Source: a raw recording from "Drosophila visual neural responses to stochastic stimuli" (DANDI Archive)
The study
The authors manipulate ion channel expression in single cell types of the fly motion-detection circuit, to ask how the timing of excitatory and inhibitory inputs relates to the speed tuning of the direction-selective T4 and T5 cells. T4 responds to light edges and receives excitation from Mi1 and Tm3 and inhibition from Mi4 and CT1.

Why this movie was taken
It is one of many recordings of neural activity in flies with different channel manipulations; it was not chosen for what it shows and may be uneventful. A living female Drosophila with RNAi against the sodium channel para in Mi1 is imaged in the optic lobe by two-photon microscopy (930 nm). Mi1 neurons carry GCaMP6f, brighter when calcium rises. One grey fluorescence panel. The clip covers 0 to 59.69 s in 195 frames, each averaging 4 raw frames, about 0.31 s apart if the stated 13 Hz is right (the series header says 3 Hz). Visual stimuli were used in the session, but their content and times in this clip are not stored. Stripes or uniform flicker are probably stray stimulus light. Stored frames appear already motion-corrected; 319 raw frames shifted by over 8 px were moved back, so black margins and jumps may remain. Smoothed by 1 px, fixed contrast, gamma 0.9, enlarged 2x, no bleaching correction. Scale not recorded; orientation may be rotated or mirrored.

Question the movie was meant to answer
How does calcium in Mi1 neurons vary over time during a visual stimulus session when para is targeted by RNAi, and where in the field?

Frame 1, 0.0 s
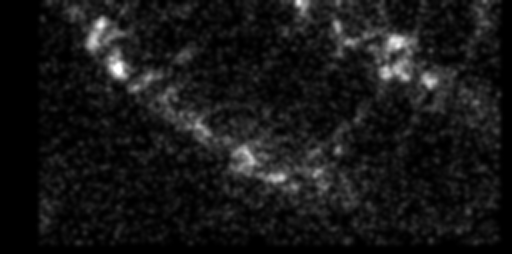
The recording shows Mi1 neurons in the optic lobe of a living fly. Mi1 is a columnar cell, repeated about once per medulla column, so the population carries a point-by-point map of the visual scene. From other work, its arbors lie in medulla layers M1, M5 and M9-10. Light increments reduce inhibitory glutamate release from L1, so Mi1 depolarises, calcium enters, and its deep terminals release acetylcholine onto T4 dendrites. Mi1 signals are largely graded, but para, the fly's main voltage-gated sodium channel, could amplify or sharpen them. The RNAi should lower para, and the experiment asks whether that alters Mi1's response timing and, through it, T4's speed tuning.

Here GCaMP6f outlines a curved band of separate patches, probably columnar arbors in one medulla layer cut along its length. A second cluster lies across a dark gap, joined to the band by only a faint trail; it could be the same layer curving back or another Mi1 arbor layer. A few arbors, including a compact one near one end of the band, far outshine their neighbours. Higher calcium, stronger indicator expression or better focus could each explain this, so one frame cannot identify active cells; later brightening and dimming must.

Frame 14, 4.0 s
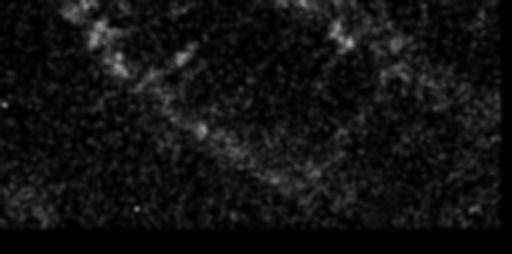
The Mi1 arbors brighten together and then fade, as a shared depolarisation and recovery would produce, but the brain moves at the moment of the fall, so this is not yet a clean calcium response. By 1.2-1.8 s both the band and the cluster are brighter, and a thin neurite between them brightens as well. If that neurite belongs to the same cells, calcium could raise it along with its arbors, so its sharpening does not by itself show that tissue moved into focus.

The signal is already falling at 2.2 s, the registration margins jump at 2.5-2.8 s, and the decline continues to about 4 s. By then the cluster's compact arbors have blurred while a short process beside the band stands out more. Calcium decay alone should dim arbors without making another process brighter, so a shift in depth probably contributes, though GCaMP6f could also decay this fast and the short process could belong to a column with a different drive.

The neurite crosses the gap and ends at the cluster, and another starts across it nearby. This favours band and cluster being two arbor layers linked by Mi1 axons over one layer curving back. Nothing here isolates an effect of para knockdown.

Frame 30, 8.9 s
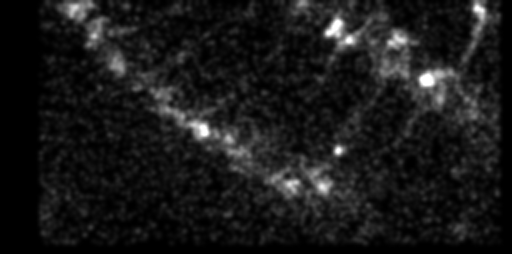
The Mi1 population brightens modestly near 5.5-6.5 s, dips at about 7.4 s, and then recovers, led by what looks like a single column. Near 5.5 s the mid-band and one cluster arbor gain signal, then fade. From about 7.7 to 8.9 s one cluster arbor, the fibre beyond it, a varicosity in the gap and the far end of the band all brighten together over about a second, while the band's opposite end barely changes. Arbors and neurites that rise in step at both sides of the gap are what depolarisation of one Mi1 cell would produce. A plane that tilts into that column would do the same, because it too would bring arbor and fibre up together.

The short process beside the band fades meanwhile, so depth or a different drive to that column contributes. Each of the rising parts is faintly present earlier in the same place, which leaves a calcium rise possible.

The cluster now resolves into separate arbors, with thin neurites descending from them roughly in parallel toward the band. This strengthens the reading of two Mi1 layers joined column by column. The process beyond the cluster may be a cell-body fibre or another axon segment.

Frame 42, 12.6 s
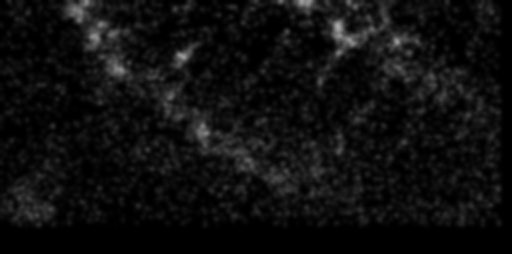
Neighbouring Mi1 columns now change out of step, the best hint so far of column-specific calcium, though tissue movement is still mixed in. The cluster's brightest arbor, near its outer end, falls to well under half by 10.8 s and then only partly recovers, while the arbor next to it, nearer the middle of the cluster, peaks at 11.4 s. The varicosity in the gap, the fibre beyond the cluster and the band's far end decline with the first arbor: the varicosity stays bright to 9.8 s and is lost by about 10.5 s. That all of these rose and fell together suggests they belong to one column. Its calcium may have fallen, or that column may have drifted out of focus; the fade lasts longer than GCaMP6f's own decay, so either calcium fell slowly or the tissue drifted.

At 12.3-12.6 s nearly all arbors dim together as the margins jump, and the short process beside the band returns, as at 4.0 s. This fall comes about 10 s after the first one. A repeated drop in calcium would explain it, but the brain also moved back to a similar position, so movement cannot be excluded. The diffuse patch beyond the band lies in newly exposed tissue and cannot be called a response.

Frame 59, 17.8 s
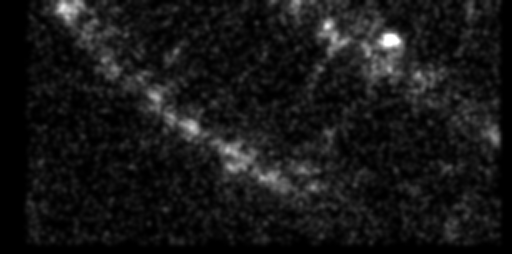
The Mi1 population stays dim and roughly steady from 12.6 to about 16.6 s, then brightens again, so a slow cycle is beginning to show. Small rises in one cluster arbor at 16.0 s and a mid-band arbor at 16.9 s come first. From 17.2 s the mid-band, the band's far end and several cluster arbors rise together, about 9-10 s after the previous rise. A shared depolarisation that repeats, perhaps to a regular visual stimulus, could pace this. The margins also jump at 17.2-17.8 s and the short process beside the band weakens, so a return of the brain to an earlier depth remains possible.

By 17.8 s a compact spot in the cluster flares far above its neighbours. It lies where the mid-cluster arbor peaked at 11.4 s, next to the outer arbor that was brightest at 8.9 s. The two are separate arbors with separate histories, which keeps the hint of column-specific calcium alive. The outer arbor stays fairly dim now while the spot is bright.

At 14.5 and 16.9 s a thin neurite runs from the cluster toward the band's far end, further supporting two arbor layers joined by Mi1 axons.

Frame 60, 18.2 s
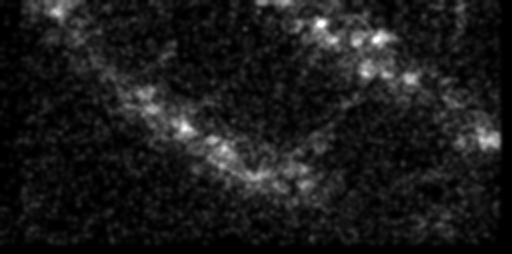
The Mi1 arbors change unevenly within one 0.3 s step, and tissue movement explains this better than a new wave of calcium. The compact arbor that flared at 17.8 s dims and becomes less round, while several neighbouring cluster arbors sharpen into separate spots and the one at the cluster's outer end brightens strongly. Light-driven depolarisation could raise calcium in those columns this quickly. However, the band and cluster also slip sideways together, the band's bright end dims, and a thin neurite appears across the gap, none of which a calcium rise alone would produce. The flare's brevity also favours a brief pass through focus, though a fast calcium transient remains possible.

The sharper arbors now form an extended row facing the band, and the neurite runs from that row to the band's far end. The "cluster" is therefore better read as a second Mi1 arbor layer, joined to the band by column axons.

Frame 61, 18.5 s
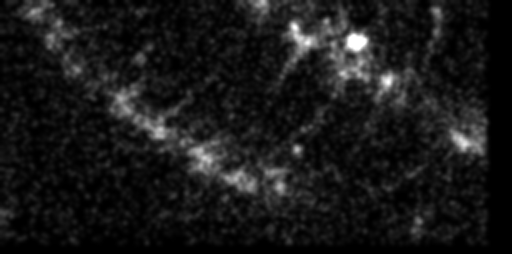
The Mi1 layers have probably moved to a slightly different depth within 0.3 s, so this single step says more about which parts of the cells are in the plane than about calcium. One compact spot in the second arbor layer becomes by far the brightest structure, while neighbouring separate arbors give way to diffuse, branched ones. A round varicosity appears in the gap and a process returns beyond the layer as the tissue slips sideways and the margin jumps. The band changes much less and both layers were already bright, so the population is in a high-signal phase on which this quick change of focus is superimposed.

At 8.9 s the varicosity flared with the outer arbor of this layer, and the compact spot was only moderately bright. Here the outer arbor brightens a little as the varicosity returns, so those two still go together and may share a column. The spot may be a thick or strongly labelled part of its arbor, but between 12.6 and 16.9 s it was no brighter than its neighbours, so labelling alone does not explain it and calcium probably adds to it.

One arbor now tapers into a neurite heading into the gap, as expected where a Mi1 axon leaves its arbor, supporting the two-layer reading.

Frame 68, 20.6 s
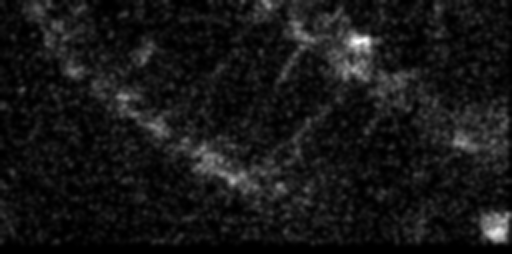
Mi1 signal dips, rises again in both arbor layers, then starts to decline, all within one bright phase that began about 17.5 s. After dimming at 18.8-19.1 s, the band and second layer brighten together at 19.4-19.7 s and decline by 20.6 s. A shared depolarisation with GCaMP6f decay could look like this. The plane is also wavering from frame to frame: the neurite tapering from one arbor is lost at 19.7 and 20.3 s but visible at 20.0 and 20.6 s, while the axon to the band's end does the opposite. This quick alternation affects some structures and not the whole population, so it is separate from the shared rise.

The compact spot stays bright throughout while its neighbours vary. It had been as dim as they were before 17 s, so it follows the population's slow rise even if it is also strongly labelled.

From 19.7 s, the arbor just below it visibly sends an axon to the band's end, and a roughly parallel neurite leaves the mid-band, strengthening the two-layer, column-by-column reading.

The rounded patch beyond the layers enters as the margin recedes, so its appearance is not a response. It stays bright while the arbors fade and could be a cell body or another arbor.

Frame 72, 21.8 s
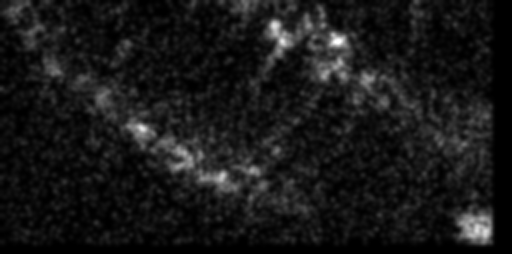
The Mi1 layers appear to leave the imaging plane briefly and return at a slightly different depth, so the fall and recovery are probably not a calcium cycle. The axon from the arbor below the compact spot sharpens at 20.9 s, then weakens as both layers dim. At 21.5 s the compact spot is much dimmer and the band becomes a diffuse strip, yet one lower arbor stays sharp, which uniform blur or falling calcium across all columns would not easily explain. The rounded patch beyond the layers, which held steady earlier, now dims to about half and recovers with the arbors, further favouring tissue movement.

By 21.8 s the spot is back and the mid-band separates into arbors again as the tissue jumps sideways. The arbor with the tapering neurite now exceeds its 20.6 s brightness. A local calcium rise could contribute, but its neurite also looks stronger, while the neighbouring axon nearly vanishes, so a changed plane is likelier. No effect of para knockdown can be separated here.

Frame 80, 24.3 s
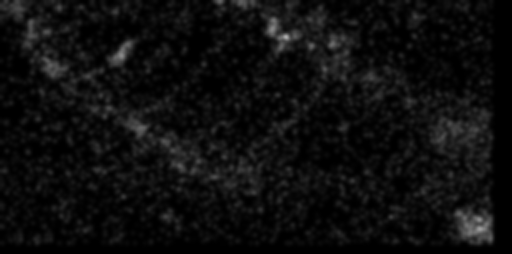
The Mi1 arbors dim over about two seconds and reach a low level by 24.3 s, probably in part because calcium falls. Similar falls began near 2.8 and 12.6 s, so the population now repeats a cycle of roughly 10 s. Both layers weaken by 22.8 s, recover partly at 23.4 s, then fade again; in that brief recovery the mid-band brightens and the arbor beside the compact spot flares, while the spot itself gains less. The band's far end drops to about a third of its 21.8 s level, while the rounded patch beyond the layers holds fairly steady until 24.0 s, so loss of laser power is unlikely. The patch may be a structure with little calcium change, or one that extends deeper than the arbors.

The short process beside the band does the opposite, brightening as the arbors dim, giving way at 23.4 s to a thinner neurite and returning by 24.0 s. Shifting depth could cause this, as could a column with the opposite drive, so movement is not excluded.

At 22.2 s two roughly parallel axons cross the gap, one reaching the mid-band and the other the band's end, reinforcing the column-by-column reading.

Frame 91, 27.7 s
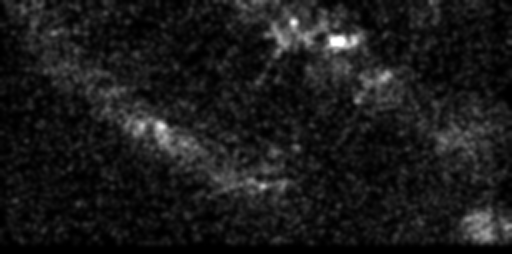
The Mi1 arbors regain signal in two phases: a gradual rise that probably includes calcium, then an abrupt step that is mostly a change of plane. After staying dim to about 25.5 s, the mid-band and several second-layer arbors strengthen through 26.5 s, and an arbor further along that layer joins by 27.1 s. This happens without a margin jump and while the rounded patch beyond the layers holds roughly steady. It also comes about 10 s after the rise at 17.5 s and about 19 s after the one at 8 s, so a shared depolarisation that recurs on a regular cycle fits well. The short process beside the band fades over the same period, so slow depth drift may still add to the gain.

At 27.7 s the margin shifts, the process is lost, the band's end nearest it blurs and the compact spot flares, much as at 17.8 s. The spot was as dim as its neighbours in the interval before, so it takes part in the population's rise as well as sharpening with focus.

Axons leave three successive second-layer arbors during this interval, roughly in parallel, which further supports the column-by-column reading.

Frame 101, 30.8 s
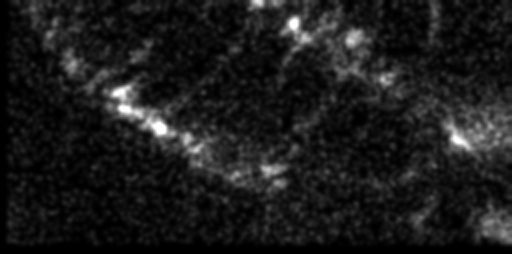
The Mi1 band first regains signal arbor by arbor, then many of its arbors sharpen at once, and only the first phase leaves much room for a local calcium rise. After the tissue slips and both layers dim at 28.3 s, one mid-band arbor recovers by 28.6 s. It stays in the same place and is bright from 29.2 to 30.2 s, while a neighbour brightens at 28.9-29.2 s and fades again. Depolarisation of single columns could do this, but a neurite sharpens beside the mid-band arbor at 30.2 s, so focus may contribute.

By 30.8 s a row of compact arbors stands out along the band, and a bright, tapered element appears at the far end of the second layer. The compact spot in that layer weakens, the rounded patch beyond dims, and new neurites appear outside both layers. A shared calcium rise would not rearrange structure this way, so a new plane is likelier for this last step, although the population as a whole is still in the bright phase that began near 27.4 s.

At 30.8 s a faint axon runs from the mid-band toward the second layer, with another roughly parallel nearer the band's end, again supporting column-by-column links.

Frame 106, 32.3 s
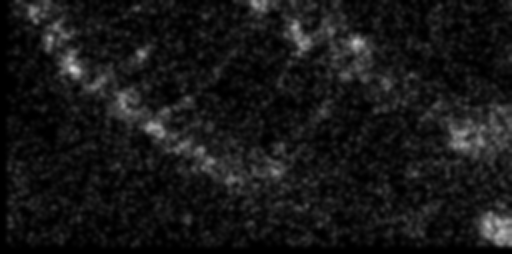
The Mi1 population loses signal again over about a second and a half, and this fall looks more like declining calcium than the earlier ones. The mid-band arbors and those toward the far end stay bright to 31.4 s, then decline steadily, so that the far end falls to under half by 32.0-32.3 s, while arbors at the band's opposite end change less. At 32.0 s the tapered element at the second layer's far end and a process outside the layers look much as they did at 30.8 s, and two axons are still sharp, so the depth is similar while the arbors are clearly dimmer. The brain no longer shifts sideways here, and the fall comes about 10 s after the one near 21.5 s.

The match is imperfect. The axon to the far end weakens at 31.7 s and returns at 32.0 s, and by 32.3 s both axons fade, the mid-band drops further, the rounded patch stays bright and the process beside the band sharpens, so some change of focus is superimposed.

At 31.4 and 32.0 s two roughly parallel axons span the gap almost end to end, the clearest support so far for Mi1 axons linking the layers column by column.

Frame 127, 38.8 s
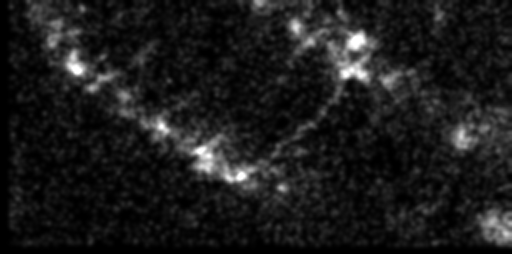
Most Mi1 arbors stay dim from 32.3 to about 37.5 s, then recover together by 38.8 s, again about 10 s after the previous rise. Within the dim phase, arbors at the band's opposite end brighten at 35.4-36.0 s along with the mid-band and one second-layer arbor. By 36.6 s the mid-band has faded but the opposite-end arbors stay bright. These columns follow a different time course from the rest, as columns viewing another part of the scene could, although focus may contribute.

The short process at 36.6 s runs right into the band, so it is probably a Mi1 axon segment from another column. It tends to brighten when most arbors are dim. It does not rise with the opposite-end arbors it approaches, so a simple swap of one set of columns for another does not explain it well; an opposite drive or a small depth change remain possible.

From 37.8 to 38.8 s the far end of the band and the second-layer arbors climb step by step, without any sideways shift. The axon joining them brightens too, but less, and the rounded patch does not keep pace. A shared depolarisation therefore fits this recovery better than a general gain in signal or a jump of plane, though some focusing of that axon is likely.

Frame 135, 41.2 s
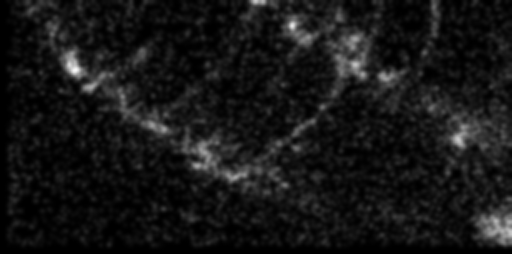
The Mi1 band dims in two steps separated by a recovery, and this interval leaves more room than most for falling calcium, though depth still wavers. From 39.1 to 40.0 s both layers fade, but the rounded patch dips too, so movement probably contributes. By 40.3 s all have largely recovered.

The second fade, through 40.9 to 41.2 s, is more informative. The axon joining the second layer to the band's far end stays traceable throughout and is sharp at 41.2 s, while the patch and the arbor near the band's opposite end stay bright. Yet the mid-band and far end weaken. Declining calcium in those columns could explain this. However, the mid-band now shows thin branches, and the second layer's compact spot becomes diffuse as a fibre sharpens beyond that layer, so a slightly different plane is at least as likely.

That fibre extends away from the band, so it may be a cell-body fibre or an axon continuing to another Mi1 layer.

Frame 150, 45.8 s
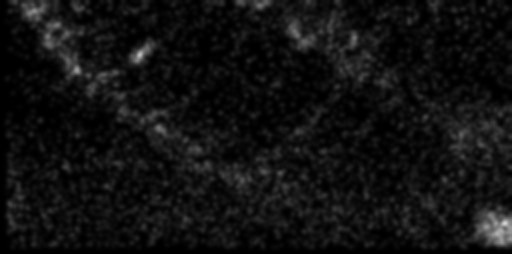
Mi1 arbors in both layers brighten once more by 41.8 s, at the end of a bright phase that has lasted about four seconds, then lose most of their signal from 42.5 s. The axon to the band's far end and the fibre beyond the second layer stay visible from 41.2 to 41.8 s, so depth changes little during the last gain. Even so, one second-layer arbor opens into a ring of bright spots, so some of the gain probably comes from focus.

The drop around 42.5-42.8 s is quick and comes about 10 s after the fall at 32.3 s, as repeating calcium cycles would. The axon and fibre fade with the arbors; calcium falling throughout the same cells could do that, so their fading does not prove that the plane moved. At 44.3 s the axon is visible faintly while the arbors stay dim, which again suggests lower calcium in tissue still in focus.

By 45.8 s the second layer's outer end and the band's far end have nearly disappeared, but arbors at the band's opposite end persist and the short process brightens. The rounded patch holds to 44.9 s, well after the arbors have fallen, so a general loss of signal did not cause their drop; it then dims by about a quarter to a third, so later dimming may include some movement.

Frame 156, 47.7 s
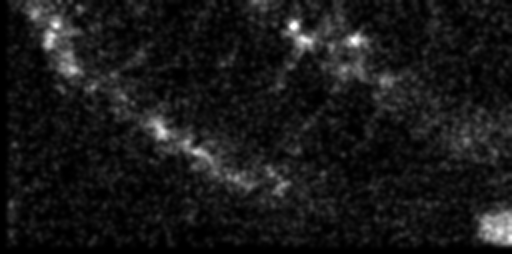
The Mi1 arbors recover in both layers by 47.7 s, and a shared calcium rise probably contributes much of it, because the recovery comes about 10 s after the rise near 37.8 s and needs no displacement of the tissue. The mid-band and second layer stay dim to 46.8 s, strengthen steadily through 47.1-47.4 s, then step up at 47.7 s. The short process beside the band fades over the last two steps, the compact spot brightens and an axon reappears from a neighbouring arbor. The rounded patch brightens too at 47.7 s, so part of that last step is focus or a general gain in signal.

One detail favours calcium. The axon to the band's far end is clearest at 46.5 s, when arbors at both its ends are dim, and fainter at 47.7 s, when they are bright, so its focus does not explain their gain.

Earlier, one arbor near the band's opposite end flares at 46.2 s and fades by 46.8 s, a pace GCaMP6f could follow. A branch beside it sharpens and fades too, so this single-column response remains only possible.

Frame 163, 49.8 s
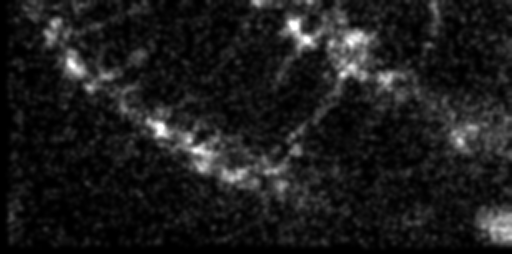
The Mi1 arbors in both layers dim slightly by 48.6 s, then brighten from 49.2 to 49.8 s, so they stay in the bright half of the slow cycle. A further calcium rise is possible, but wavering depth still accounts for part of the gain. The two axons crossing the gap come into focus at different moments. One is clearest at about 48.3 s. At 49.2 s it almost fades, while the axon to the band's far end becomes a sharp, continuous line. Calcium common to all columns would not alternate them like this.

At 49.5 s, however, the far-end axon blurs and breaks up while the arbor it leaves stays bright, so that arbor's signal does not simply follow its axon's focus. By 49.8 s the second layer's outer arbor has strengthened by more than half. The rounded patch also rises, but by only about a fifth, so a general gain or a small depth change can explain part of the increase and not all of it.

At 49.2 s the arbor visibly narrows into its axon, which reaches the band almost unbroken, among the clearest evidence yet that Mi1 axons link the layers.

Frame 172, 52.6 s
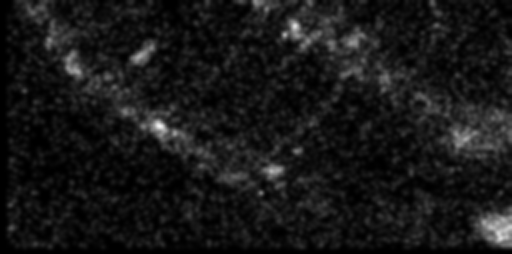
The Mi1 arbors in both layers lose signal in two steps over about two seconds, ending the bright phase that began near 47.7 s. Falling calcium probably contributes, since the final drop by 52.6 s comes about 10 s after the one at 42.5-42.8 s, but changes of focus are mixed in. At 50.5 s the arbor at the top of the far-end axon is brightest where it narrows into that sharp, continuous axon. By 50.8 s this base has faded and a spot on its opposite side flares. Signal moving within one arbor in 0.3 s suggests a depth shift, though a neighbouring cell's calcium transient could add to the spot.

By 51.1 s the band has dimmed broadly while the rounded patch stays bright, so general signal loss is unlikely. The axon is nearly lost by 51.7 s, so the dimming cannot be credited to calcium alone. At 52.0-52.3 s a mid-band arbor, the spot and other second-layer arbors brighten together, without that axon returning to its earlier sharpness, leaving room for a brief shared depolarisation. The patch also peaks at 52.3 s. By 52.6 s most arbors fade as the short process beside the band sharpens, the familiar opposition.

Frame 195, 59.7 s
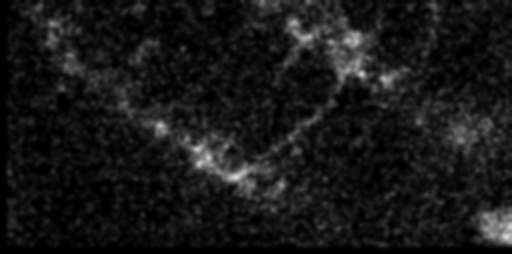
The Mi1 arbors stay mostly dim until about 57.2 s, then regain signal in both layers by 58.5 s, roughly 10-11 s after the previous rise. A shared calcium rise is the likelier main cause, because the same alternation of about five bright and five dim seconds has run through the whole recording. At 53.8 s part of the axon toward the band's far end is visible while the arbors it links are dim, which fits low calcium in tissue that is still in focus. By 58.5 s the short process has weakened, an arbor beside the compact spot flares, the spot itself rises only moderately and the fibre beyond the second layer returns. The rounded patch brightens by about a quarter, so calcium in Mi1 arbors is not the only cause.

By 59.7 s the mid-band's bright spots fade while arbors nearer the far end strengthen. The axon now runs from its second-layer arbor into a bright, curved band arbor, so one Mi1 cell very probably spans both layers. This column also came into focus, so its gain need not all mean depolarisation.

Without stimulus times or a control fly, the clip cannot show how para knockdown alters Mi1 responses.

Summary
Mi1 neurons carry light-increment signals column by column to T4. L1 input sets their largely graded depolarisation, calcium enters, and GCaMP6f brightens. Here Mi1 forms two rows of arbors across a gap, spanned by thin axons (18.2, 27.7, 41.2 and 59.7 s).

Most arbors brighten and dim on a regular cycle of about 10 s, with roughly 4-6 s in each state. They rise near 8, 17.5, 27.4, 37.8, 47.7 and 58.5 s and fall near 2.8, 12.6, 21.5, 32.3, 42.8 and 52.6 s. In the bright phase many arbors are two to three times brighter, the axon joining two of them gains less, and the rounded patch beyond the layers changes little. The same arbors and axons are in view in both phases, and the rhythm continues after 28 s, when the brain no longer shifts sideways. A shared calcium rhythm is therefore the likelier main cause.

Focus changes are real but mostly of another kind. From frame to frame, the compact spot and one axon trade places with two other axons, yet over the slow cycle these rise together. Before 28 s, several sideways jumps also coincide with the transitions, so movement adds to those.

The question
The movie largely answers when and where. Mi1 calcium probably rises and falls about every 10 s in the mid-band, the band's far end and most of the second layer. Arbors at the band's opposite end keep different time, staying bright at 36.6-37.8 s when the others are dim. The short process beside the band runs opposite to the rest, either from a different drive or from depth.

A visual stimulus probably sets the pace. Faint banding in the empty background, probably stray stimulus light, varies with the same period, and recordings from five other flies with altered Mi1 channels share the period of about 10 s. In other work, alternating 5 s full-field light and dark makes Mi1 calcium rise at light onset and settle to a plateau [PMC6845231]. The stimulus in this clip is not stored, so which phase was light is unknown.

Para's role remains unanswered. If the cycle is stimulus-driven, Mi1 still follows slow changes despite the RNAi, but there is no unmanipulated control, knockdown strength is unknown, and a 0.3 s frame interval cannot show small changes in timing.

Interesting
1. One Mi1 axon runs from a second-layer arbor into a far-end band arbor (41.2, 59.7 s), and both ends follow the slow cycle closely. One cell very probably spans both layers, so calcium could be compared between its arbors to ask whether losing para weakens signal spread. I am confident of the link, but not of any para effect. Brief flashes with volumetric imaging, in knockdown and control flies, would test it.

2. The compact second-layer spot flares at 17.8, 18.5 and 27.7 s but is as dim as its neighbours in the low phases. It probably combines a real calcium cycle with sensitivity to focus, and it is not simply a fixed bright neurite. I am moderately sure. A calcium-insensitive red marker in Mi1 would separate structure from activity.

3. The rounded patch often holds steady while arbors fade (24.0, 51.1 s). It may be a cell body with little calcium change, or a deeper arbor. Its identity is a guess. A depth stack, with membrane and nuclear markers, would show which it is, and light flashes would show whether it responds.

